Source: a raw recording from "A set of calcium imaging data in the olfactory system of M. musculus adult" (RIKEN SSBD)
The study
The authors use in vivo two-photon GCaMP imaging in adult mice to compare activity during nasal airflow and during odors at several dilutions, in sensory neurons, their axon terminals in olfactory bulb glomeruli, and mitral/tufted cells.

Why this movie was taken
It is one trial of a concentration series that also includes blank and acetophenone-mixture trials; it was not chosen for what it shows and may be uneventful. The mouse is tracheotomized, with artificial sniffing, one 0.6 s cycle (inferred). GCaMP3 reports calcium in olfactory bulb mitral/tufted cells (dendrites in glomeruli, inferred). Odor: mixture containing guaiacol, 1:8100 (read from the file label; proportions unknown). Odor times were not recorded; onset at about 55 s is inferred from other sampled trials. Both panels show the same 509 x 24 µm strip, about 0.66 µm per displayed pixel. Top: gray fluorescence, lightly smoothed. Bottom: dF/F against the mean of 48-53 s, 4 µm blur: black no change, red +30%, yellow +80%, white +150% or more, blue -25%, cyan -50%. 207 frames, 0.106 s apart, each the mean of 3 scans, cover 48.0-69.8 s of a 73 s recording. Motion and bleaching are uncorrected; detector offset is not subtracted, so percentages are approximate.

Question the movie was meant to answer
Does mitral/tufted calcium signal change around the inferred odor time at this dilution, and if so where, when and in which direction, or does it only fluctuate, for example with the sniff cycle?

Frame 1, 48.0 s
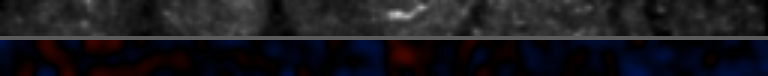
Mitral and tufted cells, the output neurons of the olfactory bulb, send apical dendrites into glomeruli, where they receive glutamate from the axons of sensory neurons that share one odorant receptor. Firing and synaptic input raise dendritic calcium, which GCaMP3 reports with a lag of a few hundred milliseconds. Periglomerular and short-axon cells can oppose this drive by inhibiting the sensory terminals and the dendrites, so an odor may raise calcium in one glomerulus and lower it in another. Airflow itself can also pace these cells, because many sensory neurons respond to mechanical pressure as well as to odor. The trial asks whether a dilute guaiacol-containing mixture changes this activity beyond the rhythm of artificial sniffing.

At present the tissue is at its pre-odor baseline. Several broad, finely textured patches of neuropil, probably glomeruli, sit between dark gaps that may be blood vessels or periglomerular borders. A short, bright, kinked process stands out in one of them, likely a thick dendrite or a strongly labelled cell. Calcium is close to its reference level, with only weak, patchy rises and dips. The strongest rise lies by the bright process, where slight tissue movement could mimic activity. One frame cannot separate sniff-linked activity from noise.

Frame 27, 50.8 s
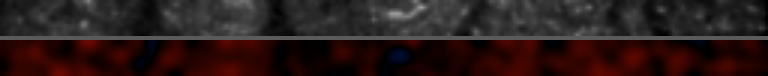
Mitral and tufted cell dendrites already follow the artificial sniff before the inferred odor time. In the rounded glomerulus calcium peaks at 48.4, 49.0, 49.6, 50.2 and 50.8 s and falls between, once per 0.6 s cycle. The swings are small: its first peak reaches about 13% above reference, later ones 3-10%, and most of the neighbouring neuropil moves by about 5-10%. At 49.0 s the rise stays largely in the rounded glomerulus and the neuropil beyond it, and it often stops at the dark gaps, so each glomerulus probably has its own input rather than sharing one brightness change.

Airflow-driven sensory input is the likeliest cause, because sensory neurons respond to air pressure as well as to odor [PMC8007577] and a blank trial in this series shows the same rhythm at the same size. The tissue hardly shifts sideways, so lateral movement is an unlikely cause, though movement in depth with breathing remains possible. The bright process shows a small dip where it earlier showed a rise. Any odor response must exceed these baseline swings.

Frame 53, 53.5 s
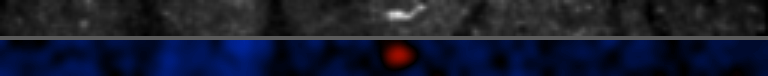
Mitral and tufted cell dendrites keep cycling with the sniff before the inferred odor time, without settling at a new level. Calcium falls to lows at 51.1, 51.7, 52.3, 52.9 and 53.5 s and rises at about 51.3, 51.9, 52.5 and 53.2 s, one 0.6 s cycle apart. The rounded glomerulus now swings from about 3% above reference to 11% below, a slightly lower level than at the start.

At 52.6 s the neuropil beyond the bright process dips while the rounded glomerulus is raised. These dendrites run slightly ahead of the rounded glomerulus in each cycle, by less than 0.1 s, so they are already falling from their own peak. Glomeruli thus probably receive the same airflow rhythm with different timing, as expected if their receptor neurons respond to airflow differently.

The bright process behaves differently: its signal climbs from 52.3 s to about 20% above reference at its core by 53.5 s, while its surroundings keep cycling. No sideways shift accompanies the rise, so slow calcium entry into one cell or a small change in focus could explain it. With onset expected near 55 s, neither change is evidence of odor.

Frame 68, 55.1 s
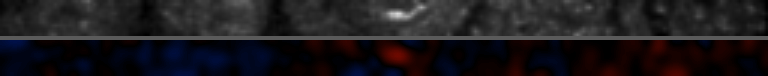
Mitral and tufted dendrites go on following the sniff, with no odor response by 55.1 s. Calcium rises at 53.7-53.8, 54.3 and 55.0 s and drops at 54.0 and 54.7 s, the same 0.6 s rhythm as before and about the same size, so airflow-paced sensory input remains the best explanation.

The rounded glomerulus, which had the largest early rises, now peaks only 1-3% above reference and falls 8-10% below it between. At 54.8 s it is still low while the neuropil beyond the bright process and the dim neuropil farther on are already recovering, so those dendrites again run slightly ahead of it. A timing difference therefore explains the mismatch without different inhibition. Weakening input or bleaching could explain the rounded glomerulus's lower level. The neuropil around the bright process scarcely follows the rhythm at all, so its receptor neurons are probably little affected by airflow.

The bright process stays raised through both phases, at about 20% in its core, then weakens to about 14% by 55.1 s. The same structure shows no such rise in a blank trial, but calcium entry and slight focus drift cannot be separated.

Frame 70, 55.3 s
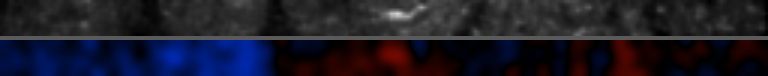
Mitral and tufted dendrites in the rounded glomerulus, and in the neuropil on its side away from the bright process, lose calcium signal over two successive frames. The rounded glomerulus goes from about 3% below reference at 55.1 s to about 13% below at 55.3 s, and the neuropil beyond it from near reference to about 6% below. Across the dark gap, dendrites around the bright process and beyond stay near baseline, dipping slightly at 55.2 s and then partly rising. Those farther dendrites turn upward a little earlier in each sniff, so the contrast between the two sides fits their usual timing.

The fall comes close to the inferred odor onset, so early odor-evoked inhibition, through periglomerular or short-axon cells, is possible. It also arrives when the next sniff trough is due, about 0.6 s after the low at 54.7 s, and it is only slightly deeper than earlier troughs of 8-11%. Withdrawal of airflow-driven input therefore explains it at least as well. Recovery within about 0.3 s would favour the rhythm; a low lasting several cycles would favour suppression. No odor-evoked excitation stands out yet.

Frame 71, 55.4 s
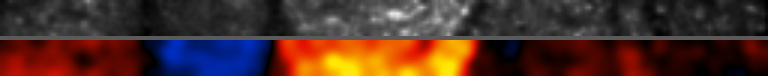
Mitral and tufted dendrites in the glomerulus around the bright process are now strongly excited. Their calcium jumps from near baseline to roughly 35-80% above it within one 0.1 s frame, several times the earlier swings of at most about 13%. The rise fills a territory about 125 µm wide and stops sharply at both borders, as expected if sensory axons sharing one receptor drive these dendrites together in a synchronous burst. The neuropil brightens throughout with its texture in place, so movement is an unlikely cause. This is the first good candidate for an odor response, close to the inferred onset; a single frame cannot show whether it lasts or repeats.

The neuropil on the rounded glomerulus's far side jumps in the same frame to about 14% above reference. That is twice its highest earlier peak and comes just after a sniff trough, so it is probably excited too rather than rebounding with the rhythm. The rounded glomerulus stays about 14% below reference. It is only just due to recover from its sniff trough, so suppression cannot yet be told from the rhythm. The two are therefore not one group, as I suggested.

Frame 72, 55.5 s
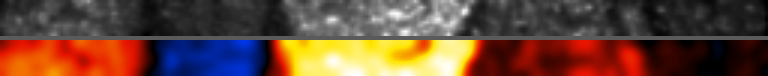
Excitation of the mitral and tufted dendrites is still building and now clearly involves a second territory. In the glomerulus around the bright process, calcium climbs to roughly 70-140% above reference within its same borders, so the burst is not a one-frame flicker. Firing and GCaMP3's lag could both contribute to this climb. A small hook-shaped patch rises less; it may be the bright process, whose high resting fluorescence would shrink its fractional change.

The neuropil beyond the rounded glomerulus rises to about 40%, more than five times its largest baseline peak, so airflow alone is an unlikely cause. The neuropil on the other side of the active glomerulus reaches only about 15%. Its pre-odor peaks were up to 8%, but in a blank trial it reached about 20% at this moment, so a stronger sniff pulse without odor could explain this rise.

The rounded glomerulus remains about 15% below reference between two rising neighbours, when its own rhythm should have brought it back to about reference. Missing this peak favours suppression, either by periglomerular or short-axon inhibition or by loss of airflow-driven input, though one missed cycle is not conclusive.

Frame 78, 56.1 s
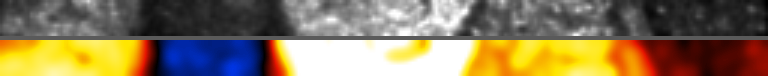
Mitral and tufted dendrites receive a second, stronger burst of drive, and excitation now clearly exceeds the baseline swings in at least three glomerular territories. The glomerulus around the bright process does not decline after its first burst, then steps up at 55.8 s past the top of the colour-coded range; its brightness suggests about 180-190% by 56.0 s. The neuropil beyond the rounded glomerulus sags to about 30%, then reaches almost 100%. The neuropil on the active glomerulus's other side follows about 0.1 s later, to 70-80%, well beyond anything airflow produced before.

The bursts begin about 0.4-0.5 s apart, close to one sniff cycle, so each inhalation probably delivers odor, and calcium sums because GCaMP3 decays slowly. The later territory may have receptors with lower affinity for this mixture.

The rounded glomerulus stays about 15% below reference through both bursts, well over one sniff cycle. In a blank trial the same glomerulus instead rises to about 17% at this time. This favours odor-linked suppression over a sniff trough. Inhibitory interneurons could cause it, but lost sensory drive would look alike; in other imaging, calcium suppression in these cells nearly always came with reduced glutamate input [PMC8059884].

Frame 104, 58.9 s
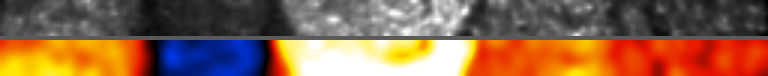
A further group of mitral and tufted dendrites joins the response stepwise, in the dim neuropil farthest from the rounded glomerulus. Its calcium first exceeds its baseline swings around 56.2 s, then peaks once per sniff at about 18, 35, 43, 48 and 51% (56.3, 56.9, 57.5, 58.1 and 58.7 s), dropping 10-20% between. Each peak comes about 0.2 s after that of the stronger territories, so it often rises while they fall. Bright spots in this neuropil stay in place, so neither spilled fluorescence nor tissue movement explains it well. Slow summation of weak receptor input probably does; glutamate input to other mouse glomeruli can likewise build over successive inhalations [PMC8059884].

The earlier responders stay excited for about 3 s and pulse with every sniff. The neuropil beyond the rounded glomerulus peaks at about 90% near 56.7, 57.2, 57.8 and 58.5 s and dips to 50-55% between. The glomerulus around the bright process lies near or past the top of the scale, but its brightness pulses in step, so sniff-paced drive rides on sustained calcium.

The rounded glomerulus remains about 10-20% below reference across several cycles, which rules out a simple sniff trough.

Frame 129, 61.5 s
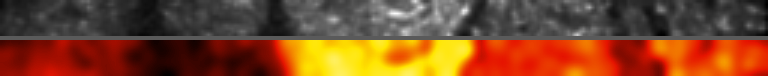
Excitation and suppression of the mitral and tufted dendrites both collapse by 61.5 s, probably because odor delivery has ended, though its timing was not recorded. Until 61.1 s the response is sustained and sniff-paced, but it weakens: peaks in the neuropil beyond the rounded glomerulus shrink from above 80% to about 75%, probably through adaptation. A peak is due at about 61.4 s. Instead that neuropil keeps falling, from about 45% at 61.1 s to 15-20% at 61.5 s, and the glomerulus around the bright process falls to about 80%, perhaps still clearing calcium at GCaMP3's slow decay.

The rounded glomerulus, still about 10-13% below reference through 61.3 s, climbs to about 8% above it within 0.2 s. This rapid return argues against bleaching or lasting focus drift and fits release from odor-driven inhibition, or restored airflow-driven input.

The late-joining dendrites remain at about 35-45%. Their rises at 59.3 and 61.1 s oppose the dips elsewhere, because they follow the sniff about 0.2 s later than the strong responders, and they may outlast the odor.

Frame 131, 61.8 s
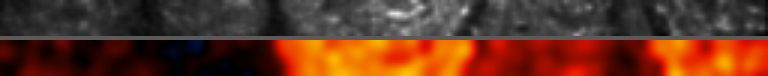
Calcium is draining out of the strongly excited mitral and tufted dendrites with no new burst, as expected if their sensory drive has stopped and GCaMP3 is reporting clearance. The glomerulus around the bright process falls steadily from about 80% to 50% in 0.2 s. The neuropil on its side away from the rounded glomerulus drops from about 38% to 19%, and that beyond the rounded glomerulus to within about 10% of reference. A sniff trough is due now, but these levels lie below the earlier troughs, so odor offset remains the better explanation. A strong renewed burst near 62.1 s would count against it.

The rounded glomerulus slips from slightly above reference to about reference. It has not returned to its suppressed level, so this probably reflects the ordinary rhythm.

The late-joining dendrites do the opposite: they rise to about 48% at 61.6 s, as high as most of their odor-period peaks, and are still above 40% at 61.8 s. Clearance alone would lower them, so they probably receive at least one more pulse of input, from slowly unbinding odorant or persistent local excitation.

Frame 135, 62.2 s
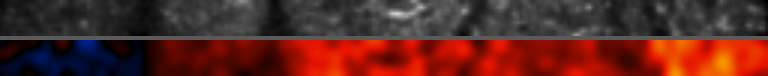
Mitral and tufted dendrites appear to be returning to airflow-paced activity as odor-evoked calcium clears. The rounded glomerulus, suppressed during the odor, dips slightly below reference at 61.9 s, then climbs to about 10% above it by 62.2 s. This comes one sniff cycle after its rise at 61.5 s and resembles its baseline swings, so input from airflow probably drives these dendrites again.

The glomerulus around the bright process keeps losing calcium, to about 25%, along a smooth decay with a time constant near half a second. The neuropil beyond it recovers from about 10% to 20%, too small a rise to count against odor offset.

The neuropil beyond the rounded glomerulus misses the rise and settles about 3% below reference, perhaps through adapted sensory input or after-inhibition. The late-joining dendrites dip to about 27% at 62.0 s, then regain about 40%. They look in step with their neighbours here, but they bottom out about 0.1 s after the rounded glomerulus and are still climbing at 62.2 s, so the later phase is not excluded.

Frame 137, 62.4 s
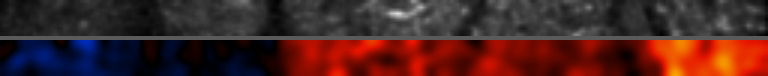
Mitral and tufted dendrites in the rounded glomerulus enter the trough of another airflow-paced cycle. Their calcium falls evenly over two frames, from about 10% above reference to roughly reference. This low comes about 0.5 s after the one at 61.9 s, close to one sniff cycle. It stays well short of the odor-period suppression, so it supports returning airflow rhythm over renewed inhibition.

The glomerulus around the bright process and the neuropil beyond it slip to about 20% and 14%, probably because the small airflow drive lapses while residual calcium clears. The neuropil beyond the rounded glomerulus deepens to about 7% below reference. Having missed the last peak, it looks more like lost input or after-inhibition than rhythm, but bleaching is not excluded.

The late-joining dendrites peak at about 43% at 62.3 s, when the rounded glomerulus is already falling, and still hold about 40%. This fits a sniff-locked pulse that arrives about 0.1 s later there, on top of slowly fading drive.

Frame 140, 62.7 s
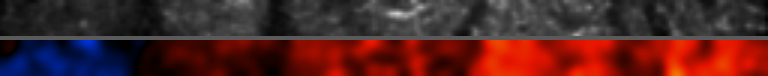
Mitral and tufted dendrites receive another pulse of input, strongest in the neuropil beyond the bright process. Calcium there climbs over three frames from about 14% to 28% above reference, highest at the border nearest the bright process. This exceeds its 62.2 s peak, so clearance has given way to new drive. The size of the pulse resembles the swings of these dendrites before the odor, so airflow probably suffices for it, but the raised level beneath suggests that lingering odorant adds to it.

The rounded glomerulus rises from just below reference to about 8% above, roughly one sniff cycle after its last peak, supporting a returning airflow rhythm. The glomerulus around the bright process eases to about 15% instead, because residual calcium clears and these dendrites hardly followed airflow even before the odor. The neuropil beyond the rounded glomerulus stays about 8% below reference, missing a second peak.

The late-joining dendrites drop to about 23% at 62.6 s before partly recovering, when the rounded glomerulus is already turning upward, so they too pulse rather than hold a steady level.

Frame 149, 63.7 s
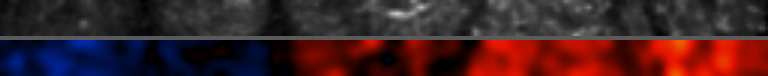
Mitral and tufted dendrites have settled back into airflow-paced cycling, and different glomeruli follow the sniff with different timing. In the rounded glomerulus, calcium peaks at about 10-14% above reference at 62.8 and 63.3 s and falls to just below reference at 63.0 and 63.7 s. With the 62.4-62.5 s low, its troughs lie about 0.6 s apart, one sniff cycle, so airflow drives it again.

The late-joining dendrites cycle too, but later: they are still high at 62.9-63.0 s, lowest at 63.2 s (about 18%) while the rounded glomerulus is already recovering, and high again at 63.4 s (about 39%). Before the odor they peaked slightly ahead of the rounded glomerulus, with about half this swing. The lag is therefore new, and suggests that these dendrites now follow lingering odor-driven input more than their original airflow drive. It also argues against a shared brightness change.

The glomerulus around the bright process pulses little and drifts to about 8%, mostly clearance. The neuropil beyond the rounded glomerulus stays about 8% low, almost without rhythm, so adapted or lost input is likely.

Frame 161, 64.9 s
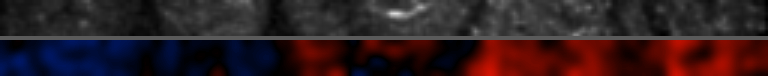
Mitral and tufted dendrites stay in airflow-paced cycling, and the lag between glomeruli repeats. In the rounded glomerulus, calcium is low at 63.7, 64.3 and 64.9 s and about 8% above reference at 64.0 and 64.5 s, so it follows each 0.6 s sniff. The late-joining dendrites are highest 0.1-0.2 s after it, at 64.1 and 64.7 s, while it is already falling. The neuropil beyond the bright process bridges the two, staying raised through both phases before dipping at 64.3 and 64.9 s. This sequence fits later or slower sensory input to some glomeruli, and the lag is far larger than before the odor, when these dendrites ran slightly ahead.

The late-joining dendrites' peaks shrink from about 39% at 63.4 s to 33% and 27%, so lingering odor drive is probably fading. The glomerulus around the bright process settles to about 3-10%. The neuropil beyond the rounded glomerulus stays about 4-9% low, with at most a weak rhythm.

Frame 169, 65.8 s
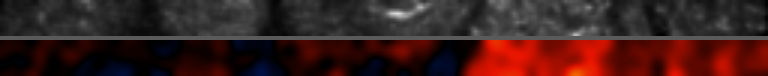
Mitral and tufted dendrites stay in airflow-paced cycling, with the lag between glomeruli intact. The rounded glomerulus is low at 64.9 and 65.5 s, one sniff cycle apart, with weak rises, to about 2-5% above reference, after each low. The late-joining dendrites again follow: low at about 9% at 65.0 s, about 23% up at 65.2-65.4 s while the rounded glomerulus is falling, and down to about 8% at 65.7 s. Their peaks have kept shrinking, from about 39% at 63.4 s, and their troughs have sunk with them. This fits a sniff-locked input that fades together with the sustained component, probably residual odor drive.

The neuropil beyond the bright process rises to about 23-26% at 65.3 and 65.8 s.

The neuropil beyond the rounded glomerulus climbs from about 7% below reference at 65.5 s to about reference at 65.8 s. Bleaching would not reverse like this, so returning input or lifting inhibition is now likelier, though one cycle cannot show whether it lasts.

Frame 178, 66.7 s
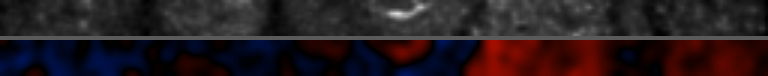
Mitral and tufted dendrites go through one more airflow-paced cycle, and the neuropil beyond the rounded glomerulus now joins it. Calcium there falls from about reference at 65.8 s to about 5% below, returns to reference at 66.4-66.5 s, then falls again, peaking about one 0.6 s sniff apart. Its recovery was thus a pulse rather than a lasting rise; returning sensory input probably drives it, from a baseline that stays slightly low.

The rounded glomerulus is low at 66.0-66.1 and 66.6 s, and the late-joining dendrites at 66.2 and 66.7 s. That lag of 0.1-0.2 s again suggests later or slower input. The late-joining peaks reach only about 16-20%, so residual odor drive is still fading.

The neuropil beyond the bright process pulses with the sniff but stays about 15-25% raised, probably through lingering drive. Around the bright process, calcium is near reference; only the process stays raised, by up to about 15%, bordered by dips. The tissue here now lies about 0.3 µm from its pre-odor position, so slight displacement explains this better than renewed excitation.

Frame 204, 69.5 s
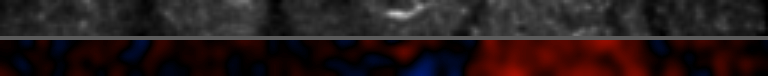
Mitral and tufted dendrites keep following the sniff while the last trace of the odor-period excitation fades. The rounded glomerulus peaks about 8-12% above reference each cycle, as at 66.9, 67.6 and 68.1 s, falls to about 5% below at 68.5 and 69.1 s, one cycle apart, and is near reference at 69.5 s. This matches its earlier timing, so airflow still probably paces it.

The late-joining dendrites reach about 12% at 67.7 s, then drop to near reference by 68.1 s, while the rounded glomerulus peaks. They gain only about 3% at 69.5 s, three cycles after 67.7 s and in the same phase. Their peak has therefore shrunk into the range of ordinary airflow swings, as expected if lingering drive ended. Their lag of about 0.15 s behind the rounded glomerulus persists, however, so the altered timing outlasts the raised level.

The neuropil beyond the bright process weakens from peaks of about 17% to troughs of 7%, recovering only to about 11%. That beyond the rounded glomerulus alternates between about 3% above and 7% below reference, its rhythm restored. The bright process's steady rise, flanked by dips through every phase, still favours slight displacement over calcium entry.

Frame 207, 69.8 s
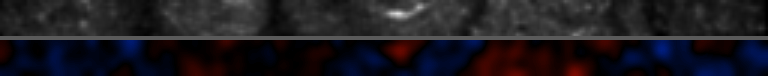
Mitral and tufted dendrites pass through one last airflow-paced trough, now close to their pre-odor levels. The rounded glomerulus falls to about 5% below reference at 69.6-69.7 s, one sniff cycle after its 69.1 s low, and is slightly above reference by 69.8 s. The late-joining dendrites drop later and are about 3% low at 69.8 s, so the lag between glomeruli persists. Their level now lies within their pre-odor swings, which supports the end of lingering drive. The neuropil beyond the bright process sinks from about 11% to 4%.

Overall, the movie shows more than sniff-linked fluctuation. From about 55.4 s until about 61.1-61.5 s, several territories were excited for many cycles, most strongly the glomerulus around the bright process, while the rounded glomerulus was suppressed. A blank trial in this series keeps the 0.6 s rhythm but shows neither change; its rounded glomerulus rises slightly instead. This fits odor-evoked excitation with suppression of one glomerulus, over an airflow rhythm present before and afterwards. The odor's timing is inferred and one trial is not a repeat. Trials with a stronger guaiacol mixture and with acetophenone mixtures excited the same territories, so the pattern is not specific to guaiacol.

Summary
Mitral and tufted cells extend dendrites into glomeruli, where sensory axons sharing one receptor excite them and local interneurons can inhibit them; GCaMP3 reports the resulting calcium with a lag. From 48 to 55 s, dendritic calcium swung by about 5-13% in step with the 0.6 s sniff cycle, as it does in a blank trial, so airflow probably paced it. At 55.4 s the glomerulus around the bright process jumped about 35-80%, with a smaller rise in the neuropil beyond the rounded glomerulus. A second burst from 55.8 s took the first to about 180-190% and recruited the neuropil on its other side. The farthest dendrites joined around 56.2 s and built up over about five sniffs to 50%. The rounded glomerulus stayed about 10-20% below reference until 61.3 s, probably through inhibition or lost airflow-driven input. Excitation and suppression both collapsed by 61.5 s. Calcium then cleared with a time constant near half a second in the strong responders, but over about 7 s in the late joiners. Sniff-paced cycling returned to the rounded glomerulus at once, and most dendrites were near their pre-odor levels by 69.8 s.

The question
The movie answers mostly yes. Dendritic calcium clearly changes near the inferred odor time, in both directions and by territory. Excitation begins at 55.4 s in two territories, exceeds baseline swings in at least three by 56.1 s, and lasts until about 61.1-61.5 s. The rounded glomerulus is suppressed over nearly the same period. Sharp territorial borders and opposite signs in neighbours argue against movement or a uniform brightness change. Sniff-locked fluctuation is also present throughout, before, during and after. A blank trial in this series shows that rhythm at similar size but no sustained excitation or suppression; its rounded glomerulus rises to about 17% at the time when here it is suppressed. Attribution to odor is therefore likely, though its timing is inferred, each condition is a single trial and the paced sniff may also move the tissue slightly. Acetophenone mixtures and a stronger guaiacol mixture excite the same territories, so the response does not identify the odor.

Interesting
1. The rounded glomerulus was suppressed exactly while its neighbours were excited. Its fall at 55.2-55.3 s coincided with a routine sniff trough, so suppression is distinguishable only from about 55.5 s, when it missed its next peak, after the neighbours' burst. Lateral inhibition and loss of sensory drive both remain possible; in other imaging, suppressed calcium in these cells nearly always came with reduced glutamate input [PMC8059884]. The sustained suppression is fairly certain, its cause is not. Imaging sensory terminals or glutamate alongside dendrites, with GABA receptors blocked locally, would separate these causes.

2. The late-joining dendrites grew sniff by sniff and were still pulsing to about 40-48% after the others had collapsed, then faded steadily over 7 s. Weak, slowly unbinding receptor input or persistent local excitation could do this. The build-up recurs in the other odor trials; the mechanism is a guess. Terminal imaging across the dilution series would test it.

3. These dendrites peaked slightly ahead of the rounded glomerulus before the odor, by about 0.06 s, but about 0.15 s behind it afterwards, even once their level had recovered. The blank shows the small lead throughout, and other odor trials show the same reversal. The late phase is therefore probably left by the odor rather than a fixed preference of the glomerulus. Confidence is moderate, since frames are 0.1 s apart and the lag comes from averaging many cycles. Longer recordings aligned to measured airflow would show how long it lasts.

